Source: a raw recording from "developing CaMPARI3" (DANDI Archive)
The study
CaMPARI is a fluorescent calcium sensor that violet light converts permanently from green to red while calcium is high. It also dims reversibly on binding calcium, the opposite sign to GCaMP. To develop CaMPARI3, the authors expressed CaMPARI1 and candidate variants in mice with viral vectors and compared them by two-photon imaging of the living visual cortex.

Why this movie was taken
It is one of many recordings for that comparison. It shows CaMPARI1 variant 10, delivered by retro-orbital injection of a PHP.N-capsid virus, in living mouse phpV10-4 (P60), about 100 µm deep, excited at 950 nm, during visual stimulation whose type and timing are not stored. Left: fluorescence. Right: the same area, with the fall below each pixel's 85th percentile in this clip, in noise units (1 black, 10 white), so a calcium rise should appear white. The clip lasts 59.6 s, 0.4 s per frame (12 raw frames averaged), with added smoothing in time and space. It is a 172x172 px crop of a 512x512 field, enlarged 2-fold; crop and excerpt were placed using the authors' traces, not at random. Motion and bleaching are uncorrected; noise mottle, tissue movement, stray light or vessel shadows can also show at right. No spatial scale; the picture may be rotated or mirrored.

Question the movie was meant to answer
Does this variant's fluorescence change detectably in visual cortex during visual stimulation, and if so where and when?

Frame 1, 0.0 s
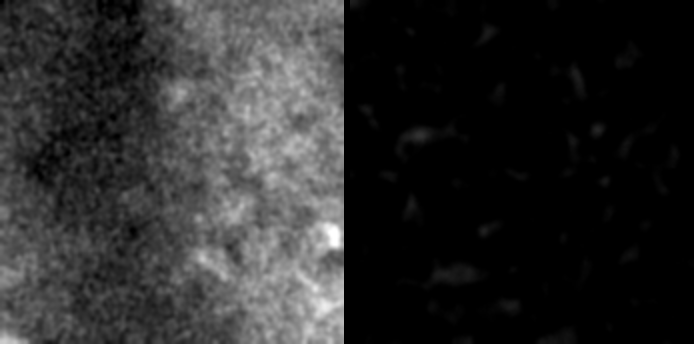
The tissue is superficial visual cortex of a living mouse, about 100 µm down, probably near the border of layers 1 and 2, where dendrites and axons tangle into neuropil among scattered cell bodies. Cells that took up the PHP.N virus make CaMPARI1 variant 10. When a neuron fires, voltage-gated channels let calcium in, and pumps and buffers then clear it over a fraction of a second to seconds. Bound calcium dims this sensor reversibly, so an active cell should lose fluorescence and then recover; the permanent conversion needs violet light, and none is described here. The experiment asks whether visual drive produces a dip large enough to see.

At this moment the sensor fills a diffuse, grainy neuropil with few clear cell outlines, plus a few brighter compact structures that could be somata or thick processes. A broad dim strip crosses the tissue, probably the shadow of an overlying vessel, though weak expression could look the same. Nearly all the tissue sits close to its own bright level, consistent with low calcium, although unbleached sensor would also favour brightness at the start. The faint curved patch within the dim strip is too weak to call a calcium rise.

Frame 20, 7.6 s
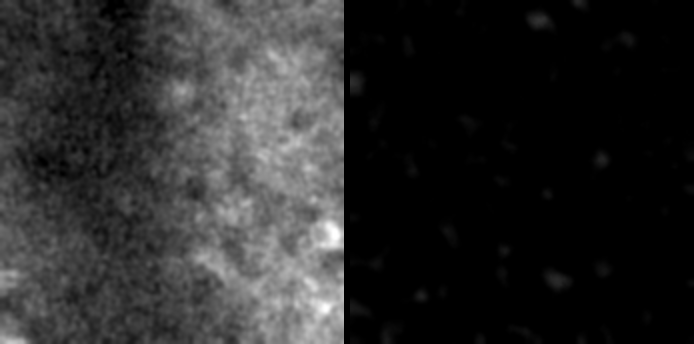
No cell shows a convincing calcium rise in these first seconds, but the tissue as a whole dims slightly. Between 0.8 and about 3 s fluorescence falls by a little over 1% in labelled neuropil and dim strip alike, recovering partly by about 6 s. A shared calcium rise in many fine processes could do this, but so could slow bleaching, blood absorbing more light or a change in stray light. The faint dips at 2.4 s, mostly in the dim strip, have faded by 5.2 s without outlining any soma or process, as photon noise would. The curved patch from the start is gone by 1.2 s, so it was probably noise.

The bright structure at the tissue's edge looks like a cell body, with a rim that is much thicker on one side and a slightly darker centre. That fits CaMPARI filling the cytoplasm but being kept out of the nucleus. It stays bright, so it gives no sign of sustained calcium entry. The stimulus may not have been on, these cells may have been silent (layer 2/3 neurons typically fire sparsely), or a few spikes may dim this variant too little to see.

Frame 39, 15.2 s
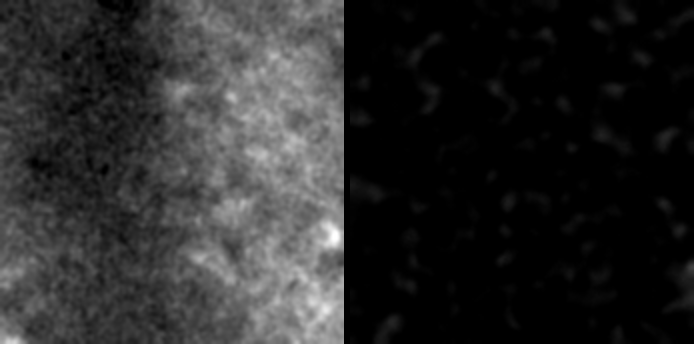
The cortex still shows no calcium rise that can be tied to a particular cell. Faint dips become more widespread at 10.0 s, nearly vanish by 11.2 s, then spread again at 12.8 and 14.0 s and thin out by 15.2 s. They appear on both sides of the dim strip's border, in different places each time, while the tissue's overall fluorescence falls and recovers by roughly 1%. So a small shared loss of light, rather than firing in particular processes, sets when the dips appear. Calcium in many processes, blood absorption and stray light could all cause it.

A slight change of focus also occurs: a sensor-poor profile in the neuropil, perhaps an unlabelled cell body or a capillary, is sharp at 11–12 s and blurs by about 13–14 s. That cannot easily explain dimming inside the strip, which has little structure to blur. The edge soma keeps its lopsided rim and stays bright throughout. A weak patch beside it at 15.2 s could be a local calcium rise, but needs to persist to count.

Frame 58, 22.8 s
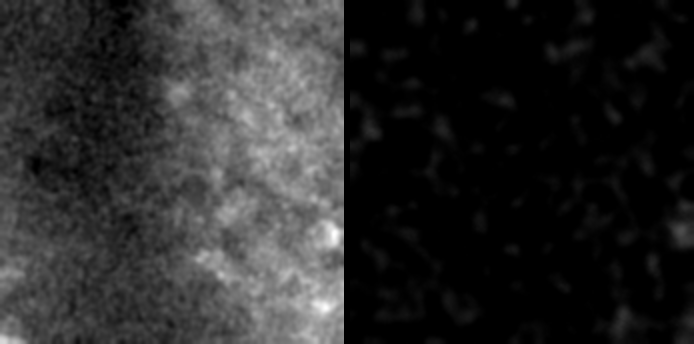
The cortex shows its broadest dimming so far, but still no clear firing in an identified cell. At 19.2 s weak dips spread through the neuropil and across the dim strip, after near-quiet at 17.6 s, and they mostly fade by 21.6 s. Fluorescence falls by about 1% in both regions, so the loss is shared and not confined to sensor-rich processes. A volley of visually driven input could raise calcium in many fine processes at once. Blood absorption or stray light could also do this; focus changes little at 19.2 s, so it is a weaker explanation.

One compact patch in the bright neuropil stays in nearly the same place from 19.2 to 20.4 s, then disappears. That makes it a candidate for a short local calcium rise, but it is only about 3% deep, within the range of the noise, and coincides with the wider dimming. The weak patch beside the edge soma at 15.2 s did not persist.

At 22.4–22.8 s the soma itself dims by about 3%. Calcium entry could cause this, but the soma and nearby structures also blur at that moment, so a brief displacement is the likelier cause.

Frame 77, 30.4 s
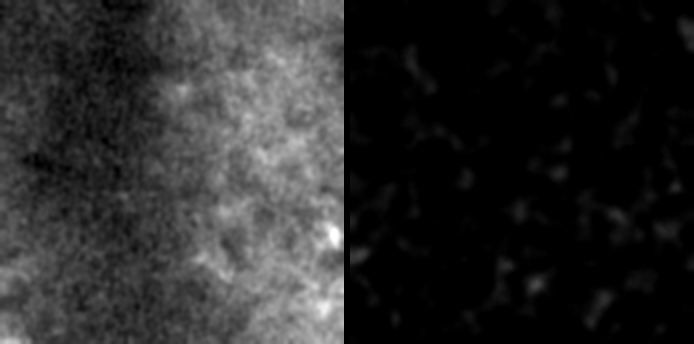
The cortex dims and recovers together once more, without any cell that looks like a neuron firing. Dips spread from 26.4 s, peak at 27.2 s and have mostly thinned by about 29–30 s, with fluorescence falling by about 1% in both the neuropil and the dim strip. This comes eight seconds after the dip at 19.2 s, which hints at a repeating drive. Visually driven calcium entry could recur this way, but a loss equally large in the sensor-poor strip suggests a diffuse source: out-of-focus neuropil, blood absorption or stray light. Because both regions fall together, independent photon noise cannot explain the whole dimming, only the changing pattern of spots within it.

The faint dip on the edge soma is gone by 24.0 s, and the soma keeps its lopsided rim. A sensor-poor profile in the neuropil, perhaps an unlabelled soma or a small vessel, remains recognisable.

The compact dip near the lower neuropil at 30.4 s is new, and would need to persist or recur to count as calcium entry.

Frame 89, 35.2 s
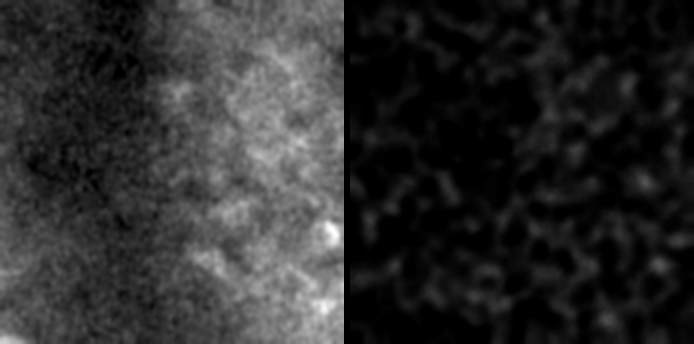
The cortex enters another shared dimming, eight seconds after the last, and this time the labelled neuropil dims more than the strip. The tissue is fairly quiet until 32.8 s, then weak dips gather from 33.6 s and form a mesh across much of it by 34.4 and 35.2 s. From 32.8 to 35.2 s fluorescence falls by about 1.4% in the labelled neuropil but only about 0.6% in the dim strip. Visually driven input raising calcium in many fine dendrites and axons could produce such a build-up, and the greater fall where sensor is abundant fits it better than the earlier dips did. A proportional loss of light, for instance to blood, would also take most from the brightest tissue.

Focus is no clear explanation: it changes little while the mesh builds. The edge soma keeps a rim around its darker centre and stays bright, with no sign of sustained calcium entry. The compact dip seen at 30.4 s was gone by 31.2 s, so it was probably noise. Whether the mesh persists or recurs will matter.

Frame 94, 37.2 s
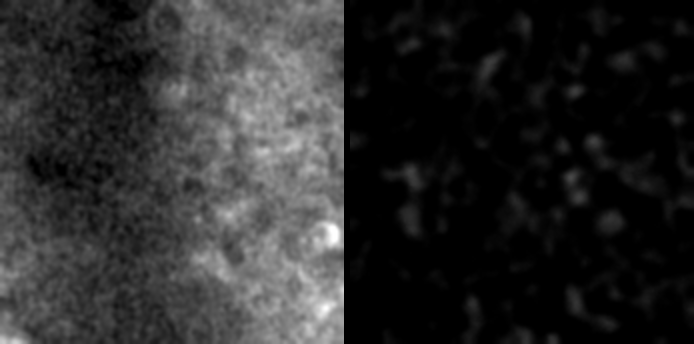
The broad dimming of the neuropil does not last. Fluorescence is lowest near 36.0 s; the mesh of weak dips holds until about 36.4 s, breaks up at 36.8 s and leaves only scattered spots by 37.2 s. Calcium clearing from many fine processes after a shared input could recover over this second or so, and so could blood volume or stray light. Round sensor-poor profiles, probably unlabelled somata or small vessels, become somewhat crisper meanwhile, so focus may have changed slightly. That does not readily explain the recovery, because the nearly featureless dim strip brightens at the same time. The case for shared activity therefore remains open, not proven.

A few compact dips remain in the neuropil from 36.8 to 37.2 s, including one beside the edge soma, but none clearly outlines a labelled cell. Another patch lasts from 36.0 s inside the dim strip, next to an especially dark cleft. It follows no labelled process and is no deeper than the noise. The edge soma stays bright, with no evidence of firing.

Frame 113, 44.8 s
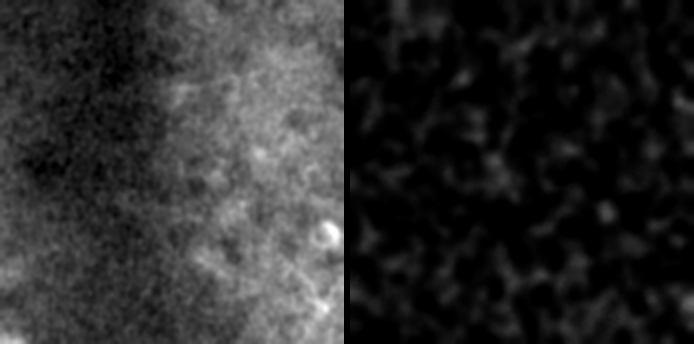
The cortex drifts into another weak, widespread dimming, with no cell clearly firing. Dips are sparse in the strip at 38.4 s, gather weakly in the labelled neuropil by 40.8 s, then form a mesh across neuropil and dim strip alike, with lows near 41.6 and 44.8 s and a partial recovery between them. Fluorescence drops by about 1% in both regions, again roughly eight seconds after the previous low. A repeating visual stimulus could drive this through calcium in neuropil, but the equal fall in the sensor-poor strip leaves a diffuse cause such as blood absorption or stray light just as likely. Photon noise would not make both regions fall together, and bleaching would not let them recover.

The edge soma dims by about 2% at 38.4 and 40.8 s. The tissue is blurred around 38–40 s and the soma again near 41 s, so displacement explains those dips at least as well as spikes. The soma's rim is clear around its nucleus again by 44.8 s, and thin processes, probably dendrites or axons, are visible nearby.

A compact dip at 44.8 s lies close to one seen at 37.2 s, in the neuropil beside that soma. Recurrence makes it a modest candidate for local calcium entry, although it outlines no labelled cell and both times fall within or just after a shared dimming.

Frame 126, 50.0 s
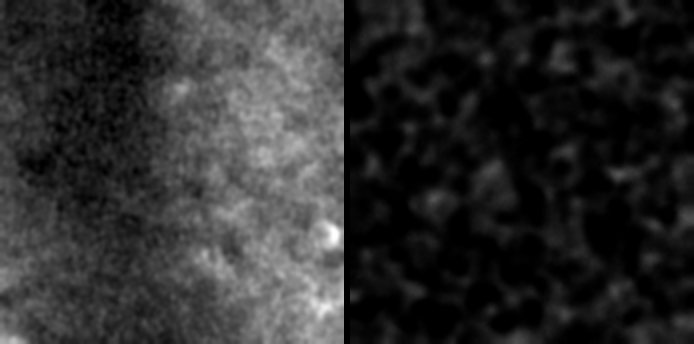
The neuropil recovers from the dimming and then dips again, still without a neuron clearly firing. Fluorescence climbs back in both regions until about 48 s, then falls by more than 1% by 50.0 s, with dips spread over neuropil and dim strip. Calcium clearing and re-entering could do this, but the dips again ignore where sensor is abundant. The fall again arrives on an interval of about eight seconds, as a repeating stimulus would give; slow vascular oscillation could also approach that pace.

The recovery is incomplete: at 48 s the tissue is still 1–2% dimmer than at the start. So a slow decline, probably bleaching or drift, underlies the faster dips and makes each later mesh look denser. The edge soma stays bright, with its thick side most prominent.

The candidate beside it is gone by about 45.6 s. Another small patch in the labelled neuropil lasts from 45.6 to 46.4 s, and a weak dip reappears close by at 49.2–50.0 s, perhaps local calcium entry but no stronger than the surrounding flicker. Two broader patches at 50.0 s, in and beside the dim strip, need to persist.

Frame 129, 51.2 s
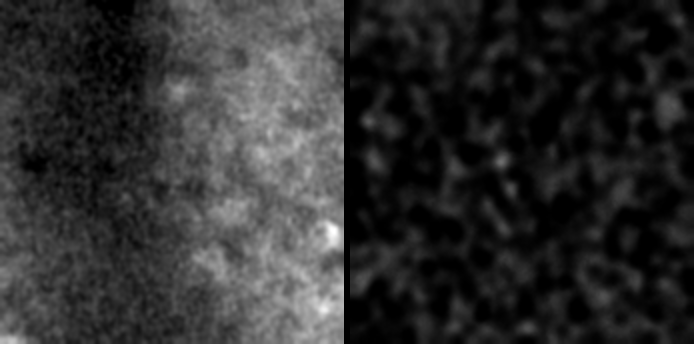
The cortex stays in its weak, widespread dimming, with no labelled neuron clearly firing. The dips break into a finer mesh that covers neuropil and dim strip alike by 51.2 s, and fluorescence has fallen by about 1.5% in each since 48 s. Calcium entry confined to sensor-rich processes should not give so even a loss. The two broad patches from 50.0 s fail the persistence test: one is gone by 50.4 s, and the other shrinks to a compact dip where the neuropil meets the dim strip.

That compact dip stays nearly in place to 51.2 s, joined by fainter spots nearby. Local calcium entry into a small process is possible, but smoothing in time prolongs any fluctuation. A short elongated dip in the upper neuropil, strongest at 50.4–50.8 s, lies where the compact candidate of 19–20 s appeared. The recurrence is worth noting, but it is already fading and outlines no labelled process.

The edge soma stays bright, with no sign of sustained calcium entry. A rounded dip building in the labelled neuropil from 50.8 s has yet to prove itself.

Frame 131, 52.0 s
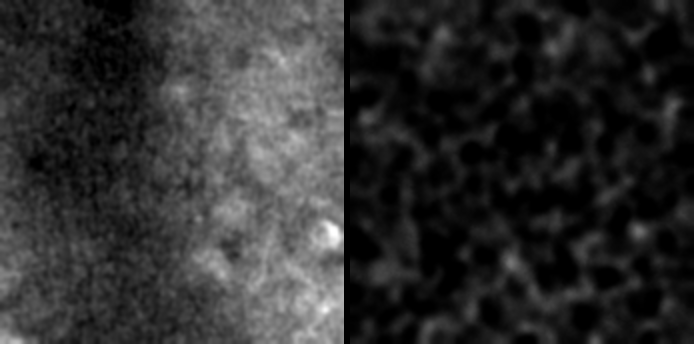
The cortex keeps its weak, widespread dimming, still with no labelled neuron clearly firing. The compact dip at the border of the dim strip fades at 51.6 s and is gone by 52.0 s. The rounded dip in the upper labelled neuropil is strongest at 51.6 s, then narrows to a streak at 52.0 s. Calcium rising and falling in a small process could take this course, but the dip follows no labelled structure and sits inside the shared dimming.

A compact dip strengthens over the three frames in the neuropil beside the edge soma. It lies about a soma's width from the 37.2 and 44.8 s candidates, so it does not count as a recurrence of them. At about 3% it is no deeper than local brightenings and dips elsewhere that noise alone can produce. A second dip grows at the lower margin of the dim strip, also outlining no cell. The edge soma itself stays bright.

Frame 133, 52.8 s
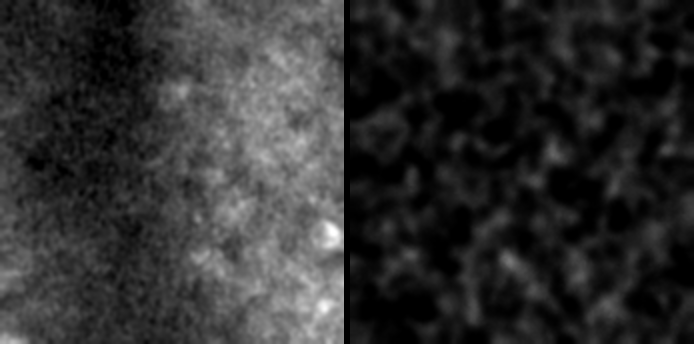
The cortex keeps its weak, widespread dimming, now at its deepest in the labelled neuropil, and still no labelled neuron clearly fires. The compact dip beside the edge soma spreads and weakens at 52.4 s and is only a faint smear by 52.8 s. Calcium clearing from a small process could take about this long, but so could a noise fluctuation drawn out by smoothing.

The dip at the lower margin of the dim strip does persist, holding its place through 52.8 s as a short oblique streak. A dendrite or axon with raised calcium could look like this. It lies inside the strip, away from the nearest bright neuropil patch, so a shift of that patch's edge would not explain it. Yet no labelled process is visible there, and its local fall of about 3% is within the range of noise. A new small dip in the neuropil above, building from 52.4 s, is no stronger than the surrounding flicker. The edge soma stays bright, with no sign of sustained calcium entry.

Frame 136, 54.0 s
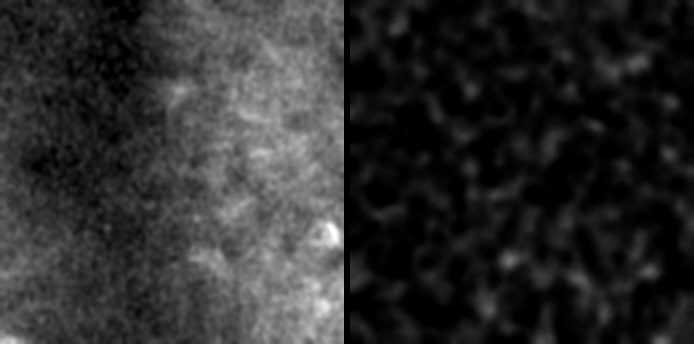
The tissue partly recovers from its weak dimming, but one small spot at the lower margin of the dim strip is slower to do so. The streak there contracts into a rounded dip by 53.2 s, is clearest at 53.2–53.6 s and weakens slightly by 54.0 s, while much of the surrounding mesh thins. Having now lasted nearly three seconds, it is among the more persistent candidates for local calcium entry, perhaps in a small dendrite or axon.

Allowing for the shared dimming, it is a local fall of about 4%. Falls and rises of that size occur elsewhere in this tissue by chance, no labelled process is visible at the spot, and sensor is sparse there, so noise drawn out by smoothing remains likely. The edge soma shows its rim around a darker nucleus and stays bright, so it shows no sign of firing.

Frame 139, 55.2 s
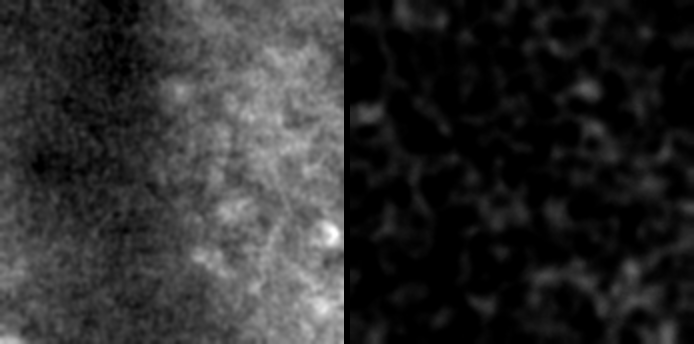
The dim strip recovers most of its fluorescence while the labelled neuropil lags, and weak dips in the lower neuropil join into a broken, curved band. The band links up at 54.4 s, is strongest around 54.8 s and weakens by 55.2 s, except for one spot below the edge soma. Calcium entering a connected stretch of dendrite or axon could dim the sensor this way, and here sensor is plentiful. A thin branching process, probably a dendrite or axon, is visible nearby, but the band does not trace it. The lagging recovery of the neuropil would itself leave dips more crowded there, so chance alignment is at least as likely.

The candidate at the lower margin of the dim strip smears at 54.4 s and is gone by 54.8 s, so its earlier persistence now counts for little. A small dip in the upper neuropil, present from 54.8 s, falls where candidates appeared at 19–20 and 50–51 s. This makes it the best recurring spot so far, but it outlines no cell and is only about 3% deep. The edge soma stays bright, with no sign of firing.

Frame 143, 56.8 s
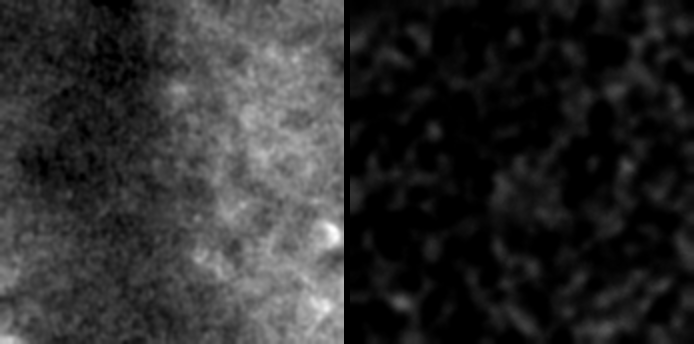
The neuropil loses its curved band of dips, and still no labelled neuron clearly fires. The band holds its shape through 55.6 s, breaks up from 56.0 s and leaves only short streaks by 56.8 s, not lined up with its earlier course. Calcium clearing from a dendrite or axon could take this long. Noise in slightly dimmed tissue would break up in the same way, and the failure to keep a course argues for noise.

A broader, very weak dip appears at 56.4 s where labelled neuropil meets the dim strip, and remains at 56.8 s. Shared input to fine processes is possible, but it is no stronger than the background flicker. A faint dip lies at the edge soma's margin at 56.8 s, beside a sensor-poor profile, perhaps an unlabelled cell or small vessel; the soma itself stays bright. The small upper-neuropil dip had faded by 56.0 s.

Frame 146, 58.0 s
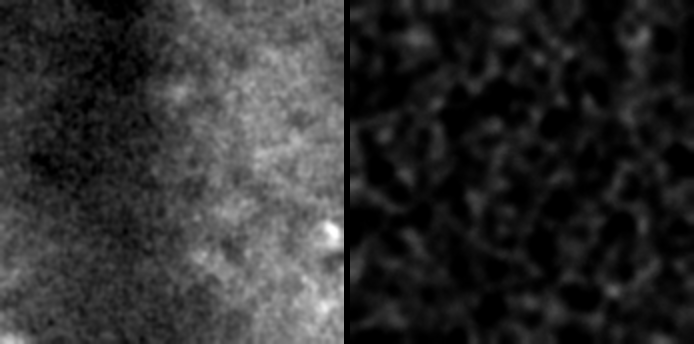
The cortex slips back into weak, widespread dimming, and still no labelled neuron clearly fires. At 57.2 s dips are thin in the dim strip but never quite cleared from the labelled neuropil; by 57.6 and 58.0 s they form a mesh across both. The strip now loses the most fluorescence, which is not what calcium entry into sensor-rich processes would give. The loss again returns on an interval of about eight seconds, so a repeating drive is plausible even if its route, neural, vascular or optical, is not. The broad dip at the border of the dim strip is already gone at 57.2 s, too brief and faint to support shared synaptic input.

One compact dip in the labelled neuropil above the edge soma peaks at 57.2 s and fades into a faint streak by 58.0 s. Calcium entering and leaving a small process could follow this course, but it matches no labelled process and is as short as smoothed noise. The edge soma keeps its thick bright side without dimming, giving no sign of firing. A dip in the uppermost neuropil, present from 57.2 s, has yet to prove itself.

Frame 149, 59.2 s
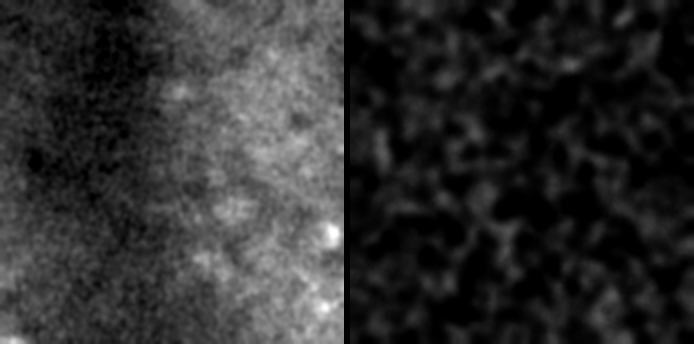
The cortex stays in its weak shared dimming, with no labelled neuron clearly firing. The uppermost neuropil dip loses its shape by 58.4 s. A branched dip forms at the border of the dim strip from 58.8 s and resembles a forking process, but no labelled process matches it there. An elongated dip grows within the strip beside the dark cleft, also away from any labelled process. With sensor so scarce there, photon noise is the simplest explanation for both. The edge soma stays bright.

Over nearly a minute, no dip both persisted or recurred in place and followed an identifiable soma or process. What does recur is a fall of about 1% across the whole area roughly every eight seconds, on top of a slow decline of about 2% over the clip. That rhythm could be a weak, shared visual response, but it is about as large in the sensor-poor strip as in labelled neuropil, so it cannot be assigned to calcium. Without stimulus times, small or sparse activity in single cells could still be missed.

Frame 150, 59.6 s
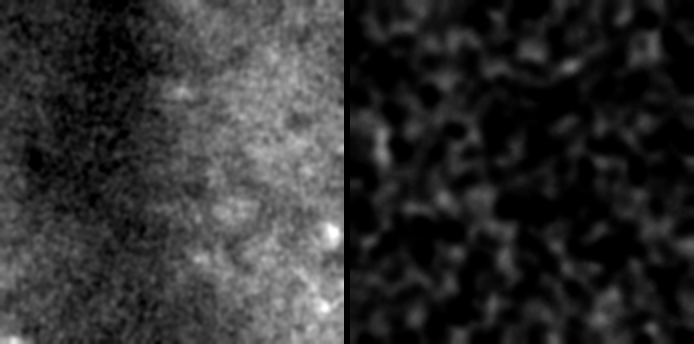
The cortex ends the clip without a labelled neuron clearly firing, although one dip within the dim strip deepens. That elongated dip, growing since 58.8 s, holds its place and is now the strongest in the tissue. Calcium entering a dendrite or axon that runs through the strip could produce this shape. However, it lies at the upper part of the dark cleft, perhaps a small vessel or an unlabelled gap, where sensor is scarce and no labelled process is visible. Its local fall of about 3.5% is within the range of noise, which is greater in this last frame because there are no later frames to average with. The clip stops before recovery could help separate the two.

The branched dip at the strip's border has already lost its fork, so its likeness to a process was probably chance. A small dip in the upper neuropil stays in place but outlines no cell, and the edge soma remains bright. No single cell shows a convincing visual response here; only the weak dimming that repeats across the whole area remains a possible one.

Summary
Neurons in superficial visual cortex carry CaMPARI1 variant 10, which dims as calcium enters during firing and brightens as calcium is cleared. Labelling is mostly diffuse neuropil, with one clear soma at the tissue's edge and a broad dim strip that is probably a vessel shadow. No neuron clearly fires. Instead the whole area dims by about 1% and recovers, over and over: near 3, 10–14, 19, 27, 36, 42–45, 50–54 and from 57 s, with brighter spells between. These dips repeat about every 8 s and ride on a slow decline of about 2% over the clip, probably bleaching or drift, which makes the late meshes look densest. Labelled neuropil and dim strip usually fall together. The soma stays bright; its deepest dip, about 3% at 22.4–22.8 s, and smaller ones at 38.4 and 40.8 s coincide with blurring, so displacement probably explains them. Otherwise the tissue moves very little.

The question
The answer is partial. No single soma or process shows a convincing response. The median peak response of mouse visual cortical neurons carrying CaMPARI1 was about 10% (PMC9871923); a fall that large would have stood out in the edge soma, whose signal wanders by only about 1%. A weaker or slower response could be missed. Local dips, including those at 51.2–54.0 and 58.8–59.6 s, are no deeper or commoner than chance brightenings. The shared dimming is the best candidate for a visual response. Closely related CaMPARI recordings used 4 s gratings followed by 4 or 8 s of gray (PMC9871923), so an 8 s cycle is what such a stimulus could give. A deeper recording from this same mouse shows the same 8 s rhythm at nearly the same phase from the recording's start. The dip at 34–36 s, about twice as deep in labelled neuropil as in the strip, fits calcium best; gratings do drive strong, reliable neuropil responses (PMC5519560). But averaged over all cycles, the loss is about as large in the sensor-poor strip, so blood absorption or stray light from the display is not excluded. Without stimulus times the link to vision is a guess, and this small crop cannot speak for the whole field.

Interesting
1. The 8 s rhythm. I am fairly sure it is real, but unsure of its cause. It could be shared neuropil calcium, display light leaking into the detector, or blood volume, since oscillating visual stimuli can entrain vessel rhythms in mouse cortex (PMC11023696). Stimulus times, a vessel dye, a calcium-insensitive protein in the same cells and a run with the laser off would separate these.

2. In that deeper recording, one whole soma dims by about 8% for some ten seconds while a neighbouring soma changes by about 1%. This suggests the variant can report a single cell's calcium in this animal, and that the silence here is not simply a failure of the sensor. I am moderately sure, as movement of that one cell was not excluded. Repeated trials with simultaneous electrical recording would test it.

3. The edge soma has a lopsided bright rim around a slightly darker centre, suggesting that the nucleus excludes sensor, so somatic dips should be sought in the rim. Several sensor-poor profiles nearby may be unlabelled somata, meaning incomplete viral uptake, or small vessels. I am fairly confident these are real structures. A z-stack with nuclear and vessel stains would identify them.

